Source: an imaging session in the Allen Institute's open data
# Inhibitory cells in visual cortex ramp up between rewards, even before the mouse licks for them

A mouse looks at a motionless pattern of stripes. Every seven seconds or so the stripes turn and a drop of water arrives. Between one drop and the next, half of the inhibitory neurons recorded in its primary visual cortex grow steadily more active. The next change knocks them down, and they start again.

It looks like anticipation, but this session, from the first stage of training, suggests something plainer. The climb was there in the first minutes, while the mouse's licking still bore no relation to the water. A cell's climb depended on which picture was on the screen, although every picture led to the same reward. The likeliest reading is that each new image sets off a slow handover from one set of inhibitory cells to another, and that this takes about as long as the wait for the next drop.

## The circuit and the experiment

Cortical inhibition comes from several families of cells. Parvalbumin (PV) cells inhibit the cell bodies of excitatory neurons, and somatostatin (SST) cells inhibit their dendrites. VIP cells mainly inhibit SST cells and are inhibited by them in return. Layer 1 has further types of its own. In this four-month-old male mouse, the calcium indicator jGCaMP8s was targeted to all inhibitory neurons. The families were therefore seen side by side, but they cannot be told apart, and every family name attached to a result below is a guess.

Eight planes, from 48 to 306 µm deep, were imaged about 11 times a second. They held 452 cells, after removing 38 second views of cells that appeared in two planes. Activity is given as fluorescence above a cell's baseline (% ΔF/F), and differences in it as percentage points.

For 15 minutes a static grating switched between vertical and horizontal, 118 times, at intervals of 5.9 to 11.7 s. Each orientation came in two versions, half a turn apart, making four pictures in all. Their appearance is inferred from the logged angles. Water followed every change after about 0.12 s, whatever the mouse did, so later responses may reflect the water as well as the picture. The mouse was head-fixed on a disc and ran for 84% of the time.

## A change starts with a burst, strongest in the deeper cells

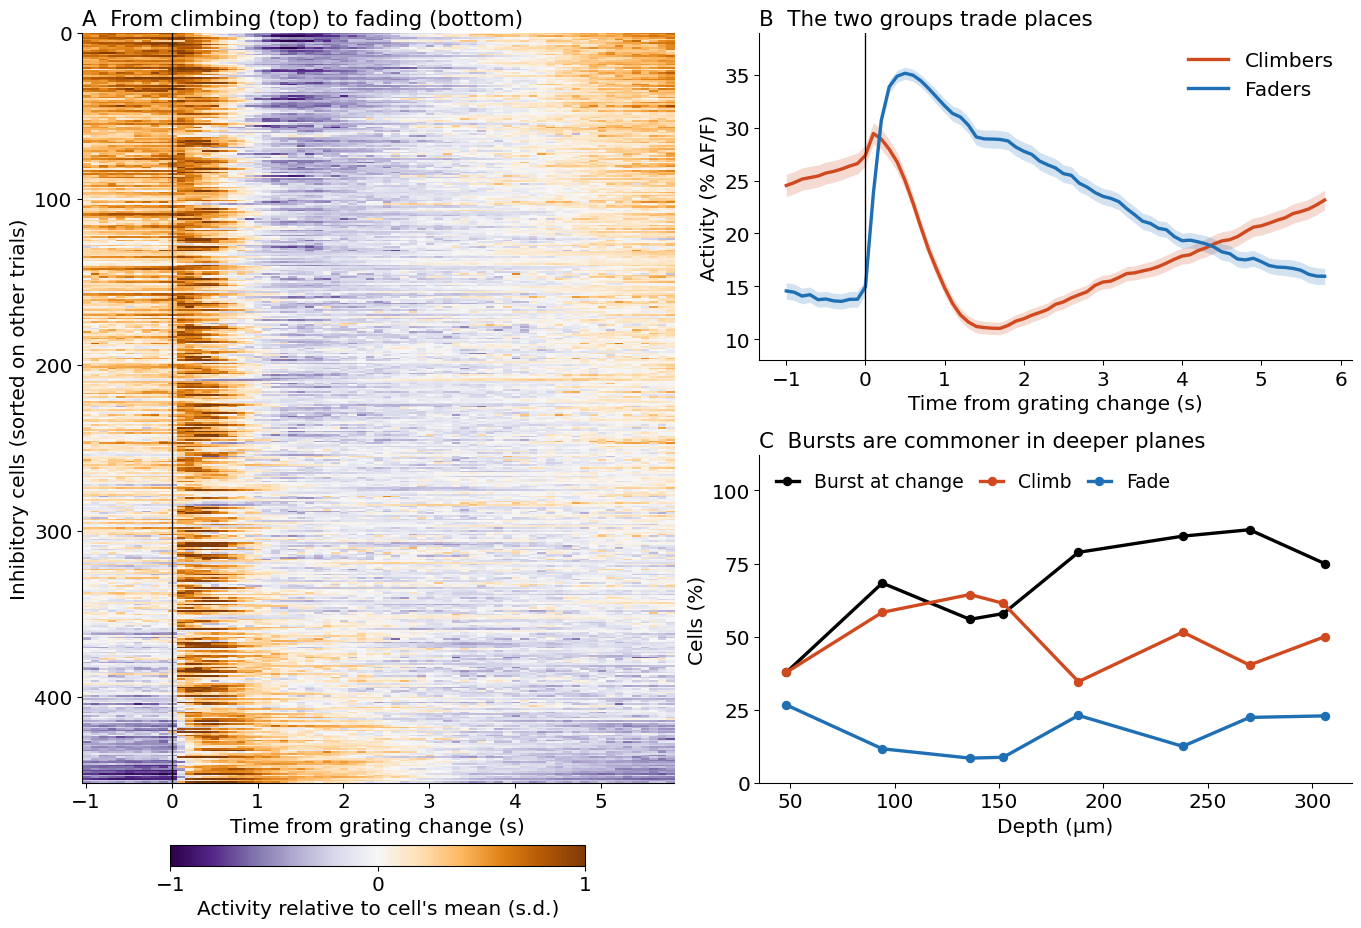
*A: every cell's mean response to a change. B: the two groups described below, chosen on one half of the trials and shown on the other. C: the share of cells with each behaviour at each depth. Bands in all figures are standard errors across trials.*

Of the 452 cells, 313 (69%) brightened within 0.4 s of a change, by a median of 8 points, and 47 dimmed. The population burst reached half its height in about 50 ms, before the water was released. The session's very first grating came without water and still evoked a similar pattern across cells (correlation 0.63). The burst is therefore visual.

Depth mattered. The burst appeared in 38% of cells at 48 µm, in layer 1, in 61% at 94–152 µm, and in 82% at 188–306 µm. Its median size across all cells in those three bands was 1, 2 and 8 points. Some weak bursts may be borrowed from the neuropil, the mesh of fibres around each cell. A harsher subtraction of that light left 55% of cells responding, and the depth gradient remained.

The probable source is feedforward excitation rising from layer 4, which is known to recruit PV cells quickly. The upper layers hold a larger share of other families.

## Inhibition then passes from faders to climbers

Between about 2 and 5 s after a change, with nothing moving on the screen, 227 cells (50%) became reliably more active and 75 (17%) became less active. I call them climbers and faders. The same test at arbitrary times found none of either. The groups are the two ends of a continuum, and the larger a cell's burst, the less it climbed (rank correlation −0.50).

Faders rose by about 20 points to a peak at 0.5 s, then lost 11 points between the second and fifth seconds. Climbers gave a small blip, fell by 13 points to a trough near 1.7 s, and regained 9.5 points over that same period. The two averages crossed at 4.4 s. During the 23 waits longer than 9 s, only two of them in the first three minutes, climbers added a further 7 points between about 5 and 8.5 s, while running speed held at 24 cm/s. Climbers were commonest at 94–152 µm, where they made up 61% of cells, against 43% elsewhere.

Calcium lags behind firing and stretches these curves. Firing inferred from the fluorescence rose sixfold in faders at the change. In climbers it dropped to a fifth of its earlier level within a second and had recovered by about 5 s. The latest part of the climb may thus partly reflect accumulating calcium.

Movement contributes, because the mouse slowed after most changes and then sped up. On eight trials when it ran on without slowing, the climbers' dip was 11 points, against 14 when it slowed. Still, 210 of the 227 climbers kept their climb when running and licking were accounted for, and 149 did so even when behaviour was credited with everything it could explain. Stray light does not produce the split either: the neuropil around faders brightened slightly, just like the neuropil around climbers.

Other work offers a mechanism. During ten seconds of a high-contrast drifting grating, VIP and PV cells in mouse visual cortex grow more active while most SST cells weaken (Heintz and colleagues, 2022, Nature Communications). My guess is that many faders are SST cells, which suppress VIP and PV cells at the change and release them as they adapt. Trials with a steeper fade did not have a steeper climb (correlation −0.02 over 60 running trials), but fluctuations shared by all cells could hide such a seesaw. Removing them exposed a link (correlation about 0.4), though the removal can itself create one. Direct inhibition and separate inputs both remain possible.

## The climb comes before the licking habit

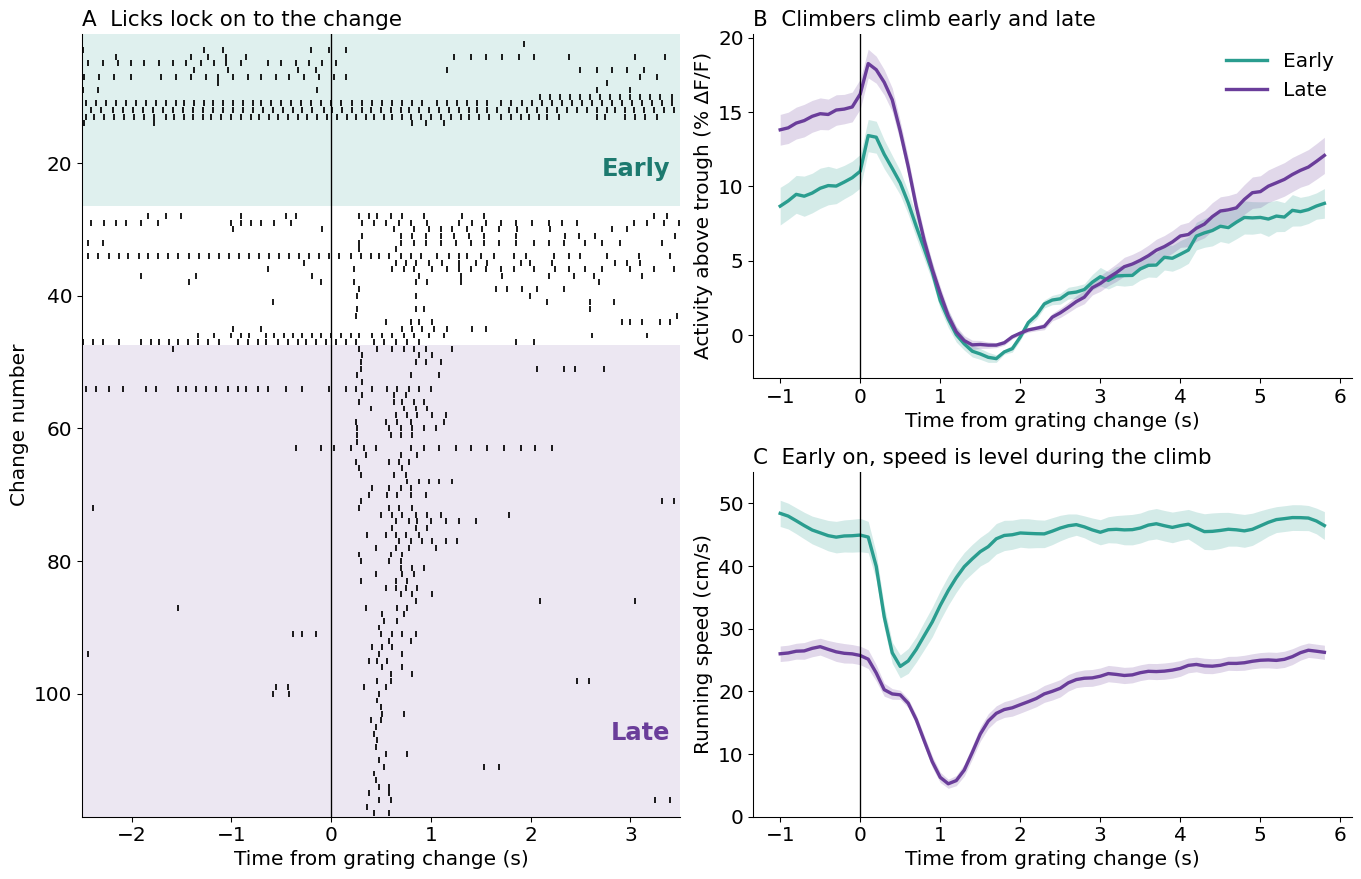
*A: licks around every change. B: climbers in the early and late periods, aligned at their trough. C: running speed in the same periods.*

The mouse's behaviour changed sharply within the session. During the first 26 changes, about three minutes, it ran at some 45 cm/s and slowed briefly when the grating turned. Its spout contacts were unrelated to the water. They followed 27% of changes within a second, against 33% expected by chance, and twelve changes in a row drew none. Then it largely stopped running for two minutes and began to lick after the drops. From the 48th change onward it licked after all 71, with a median delay of 0.43 s, and licked in the second before only five. It may have been responding to the water or the valve rather than to the picture.

The climbers did not wait for this habit. Cells identified from the late trials alone were already climbing on 24 of the first 26 trials, including the very first. The climb measured 8.1 points early and 10.4 points late, a difference within trial-to-trial variation (p = 0.13). Cells also kept their places between climbing and fading (correlation 0.77 between the periods). In the early period, speed was level throughout the climb.

Two things did grow. The climbers' fall at the change deepened from 11 to 16 points (p = 0.002). Their climb also flattened less, gaining 4.5 points between about 3 and 5.5 s early in the session and 7 points late (p = 0.02). By then the mouse was almost stopping to drink, and running and licking accounted for about half or more of each increase. A learned addition remains possible. Licking itself added essentially nothing to the prediction of most cells' activity.

In well-trained mice, VIP cells ramp up between familiar images and are suppressed when an image appears. Timing and reward expectation have been proposed as explanations (Garrett and colleagues, 2020, eLife). That ramp occurs on a grey screen and is faster, so it need not be the same phenomenon. This session shows that inhibitory cells can produce a ramp of that general shape before licking follows the reward, although licking is only an indirect guide to what a mouse expects.

## The slow activity tells which picture is on the screen

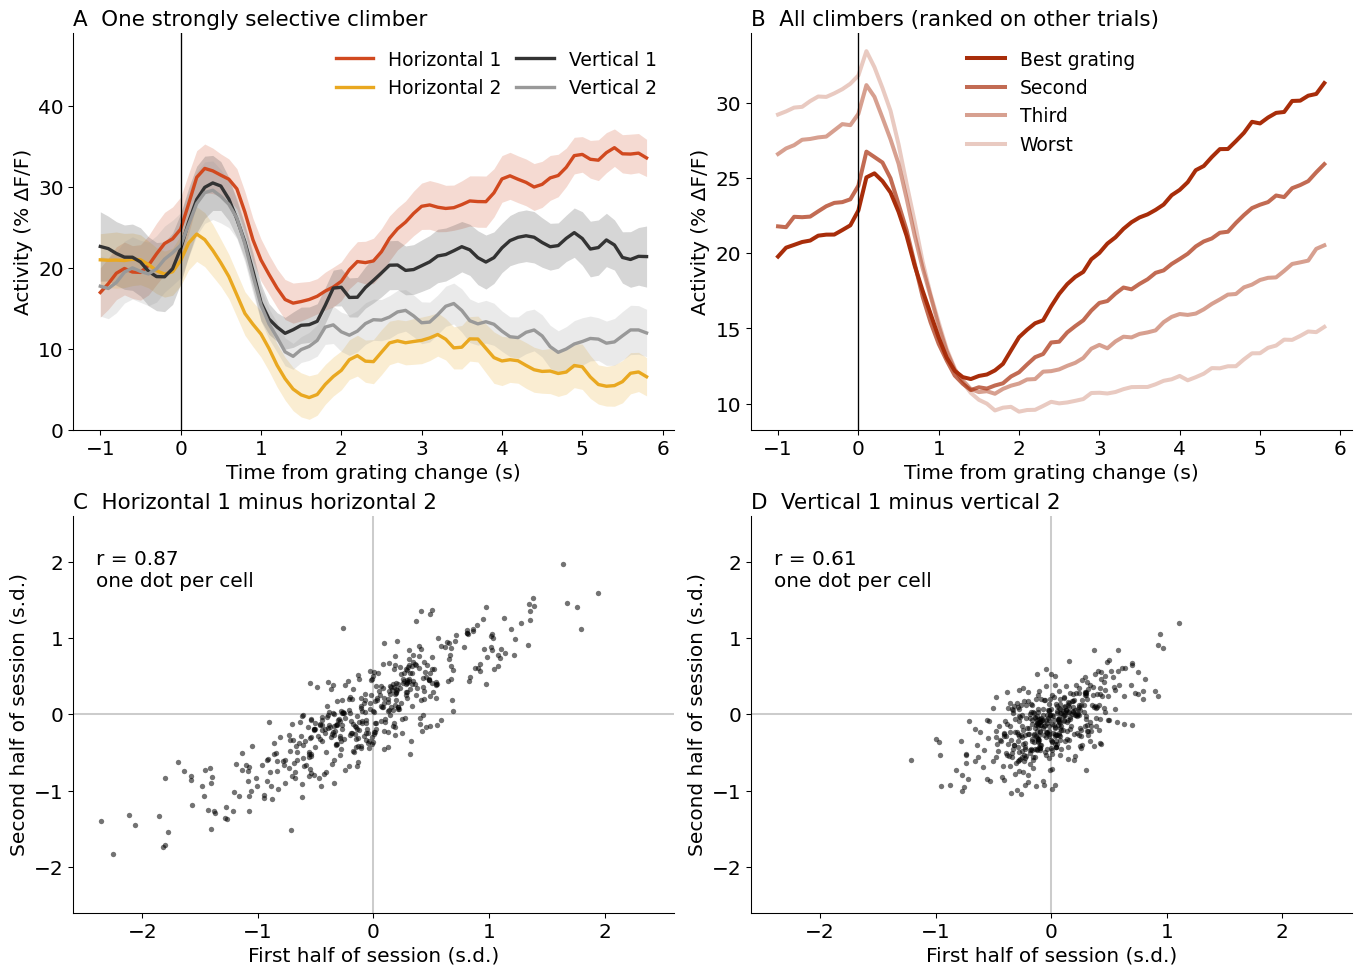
*A: one climber, chosen for its strong preference. B: the mean of all climbers for each cell's best to worst picture. The order is reversed before the change because orientations alternate. C and D: each cell's preference between two versions of one orientation, in the two halves of the session.*

A pure signal of elapsed time or coming water should be the same for all four pictures. A cell's climb was not. Climbers gained 15.6 points during their best picture and 4.2 during their worst, measured on trials that played no part in the ranking. Allowing for running left these figures almost unchanged. Favourites differed, and the group as a whole climbed 7 to 11 points for every picture, so a common signal scaled by each cell's preference remains possible.

The four curves meet at the trough partly because calcium from the previous picture lingers. Preferences were already present there: inferred firing was about twice as high for the best picture as for the worst.

Three to six seconds after a change, allowing for running and drift, 289 cells (64%) distinguished vertical from horizontal. At 5 s, the population identified which of the four pictures was present on 93% of held-out trials, where chance is 25%. A readout built from the first three minutes was still right on 84% of the late trials.

The surprise lies within one orientation. The two horizontal gratings should differ only in where their light and dark stripes fall, yet 240 cells (53%) told them apart. Of these, 122 preferred one and 118 the other. Shuffled labels typically yielded no such cells. The preferences repeated between the two halves of the session (correlation 0.87) and were at least as large as those for orientation. Cells within 50 µm of one another across the cortical surface, in different planes, were no more alike than chance. That argues against a shared optical artefact.

Inhibitory cells are often described as broadly tuned because they pool many excitatory neighbours. Pooling apparently does not erase stripe position here. Each cell probably receives an uneven sample of inputs that respond to light or dark at particular places.

The two vertical gratings were distinguished by only 80 cells (18%), with differences about half as large. Eye movements could explain this. Saccades in head-fixed mice are largely horizontal (Zahler and colleagues, 2021, eLife). They would slide vertical stripes across a receptive field while leaving horizontal stripes in place. No eye record was available to test the idea, and the stripe edges may simply have fallen more favourably for one orientation.

A single episode hints at where the selectivity comes from. After the last grating ended, faders sank to 9% ΔF/F, about their level for their worst picture. Climbers stayed at 32%, about their level for their best. A climber's best picture may therefore be the one that inhibits it least, which would fit the known suppression of VIP cells by high contrast (Millman and colleagues, 2020, eLife). The evidence is thin. The mouse was running faster then, and climbers were not high in the seconds before the first grating, when their baseline is poorly known.

## Earlier pictures leave at most a small mark

Cells may carry a trace of the horizontal grating they saw last, across 6 to 12 s of vertical stripes. When horizontal stripes returned, the population pattern leaned away from the version seen before, by 5 to 11% of the difference between the two horizontal patterns. The evidence is marginal (p = 0.02 to 0.15, depending on how running and drift are allowed for), and nothing was detectable for the vertical pair. Slowly recovering adaptation in position-specific inputs, anywhere from the retina onward, would produce such a lean.

Two other apparent memories are less than they seem. The identity of a horizontal grating could be read with 98% accuracy 3 to 4 s after it had gone. Inferred firing gave only about 70%, against 50% by chance, and no longer resembled that grating's pattern, so most of this is probably lingering calcium. Faders also gave a larger burst after waits above 9 s than after waits below 6.5 s, 16 points against 14. But they started from a lower level and reached a lower peak. Long waits mainly gave them more time to fade.

Over minutes, the mean burst across all cells shrank by about 30%, from 9.0 points on the first ten changes to 6.3 in the late period. It was already down to 7.3 before the licking habit began, and it declined no further within the late period. The cells that burst most stayed the same (correlation 0.92). Early habituation, settling arousal or the higher background activity late in the session could each contribute.

## All of it rides on a steady activity that falls when the mouse stops

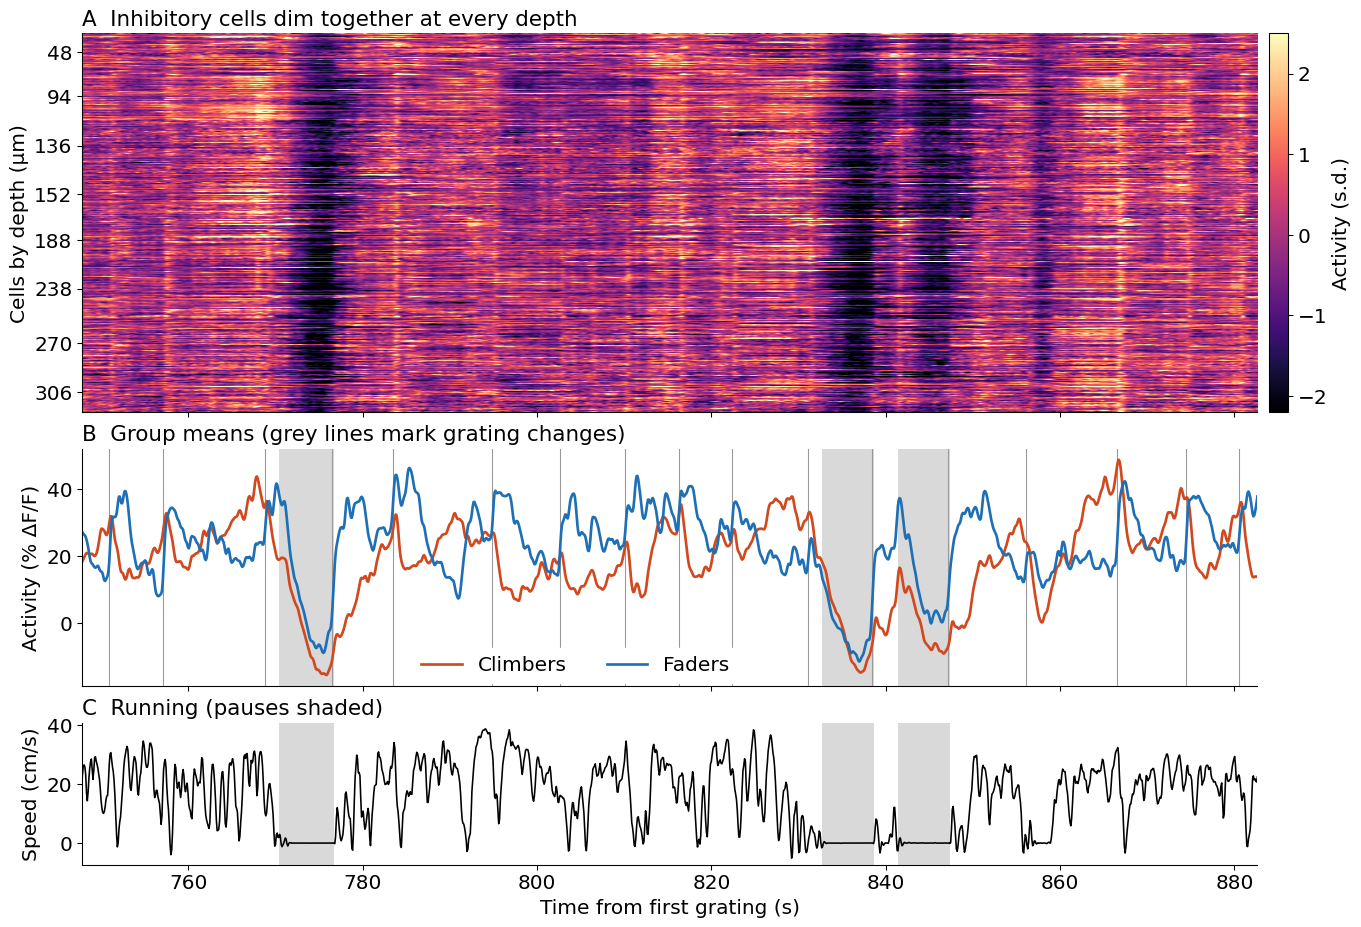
*Just over two minutes late in the session, including the three longest pauses in running.*

These cells were far from sparse. Their fluorescence wandered around a raised level instead of rising in rare, isolated peaks. The median skewness, which is zero for symmetrical fluctuations, was 0.3, and only about 1% of cells exceeded 2. Single bursts were modest against this background. On a typical change, only about 13% of cells rose more than two standard deviations above their ordinary fluctuations, compared with 3% just beforehand. The burst is a small push shared by many cells, although the strongest tenth supplied 36% of it.

The size of the background became plain in eight pauses, when the mouse stood still for more than 2.5 s. Activity was lower than during running in 96% of cells. The drop was reliable in 377 cells, and only three reliably went the other way. Mean activity fell by 27 points, about four times the mean burst, and inferred firing fell to about a fifth. Climbers and faders sank together, and in the long pauses the climbers fell through the seconds when they would normally climb.

A shift of focus is an unlikely cause. All eight depths dimmed, and 37 of 38 cells seen in two planes dimmed in both views, whereas a shift should often brighten one. The visual burst survived. It measured 7.2 points on eight changes that followed near-stillness and 6.5 on the rest, although the mouse often moved just afterwards.

Running is known to raise the activity of VIP, SST and PV cells alike during visual stimulation (Pakan and colleagues, 2016, eLife). The near-unanimity here agrees with that, probably through neuromodulatory input together with stronger local excitation. The pauses supplied only 22 s of settled stillness, and without a pupil record, running cannot be separated from arousal.

## What this circuit appears to do

In this one mouse, running or the arousal that goes with it kept nearly the whole inhibitory population active. Each rewarded change briefly drove the deeper cells and the faders, and suppressed the climbers. Over the next five seconds or more the balance reversed, settling into a pattern specific to the picture, apparently down to the position of its stripes.

If the guesses about cell families are right, inhibition of excitatory cells shifts away from their dendrites as an image ages. The same shift would give the cortex a rough measure of time since the last change, which later training could put to use. Testing that would take identified cell types, changes without water, and water without changes.

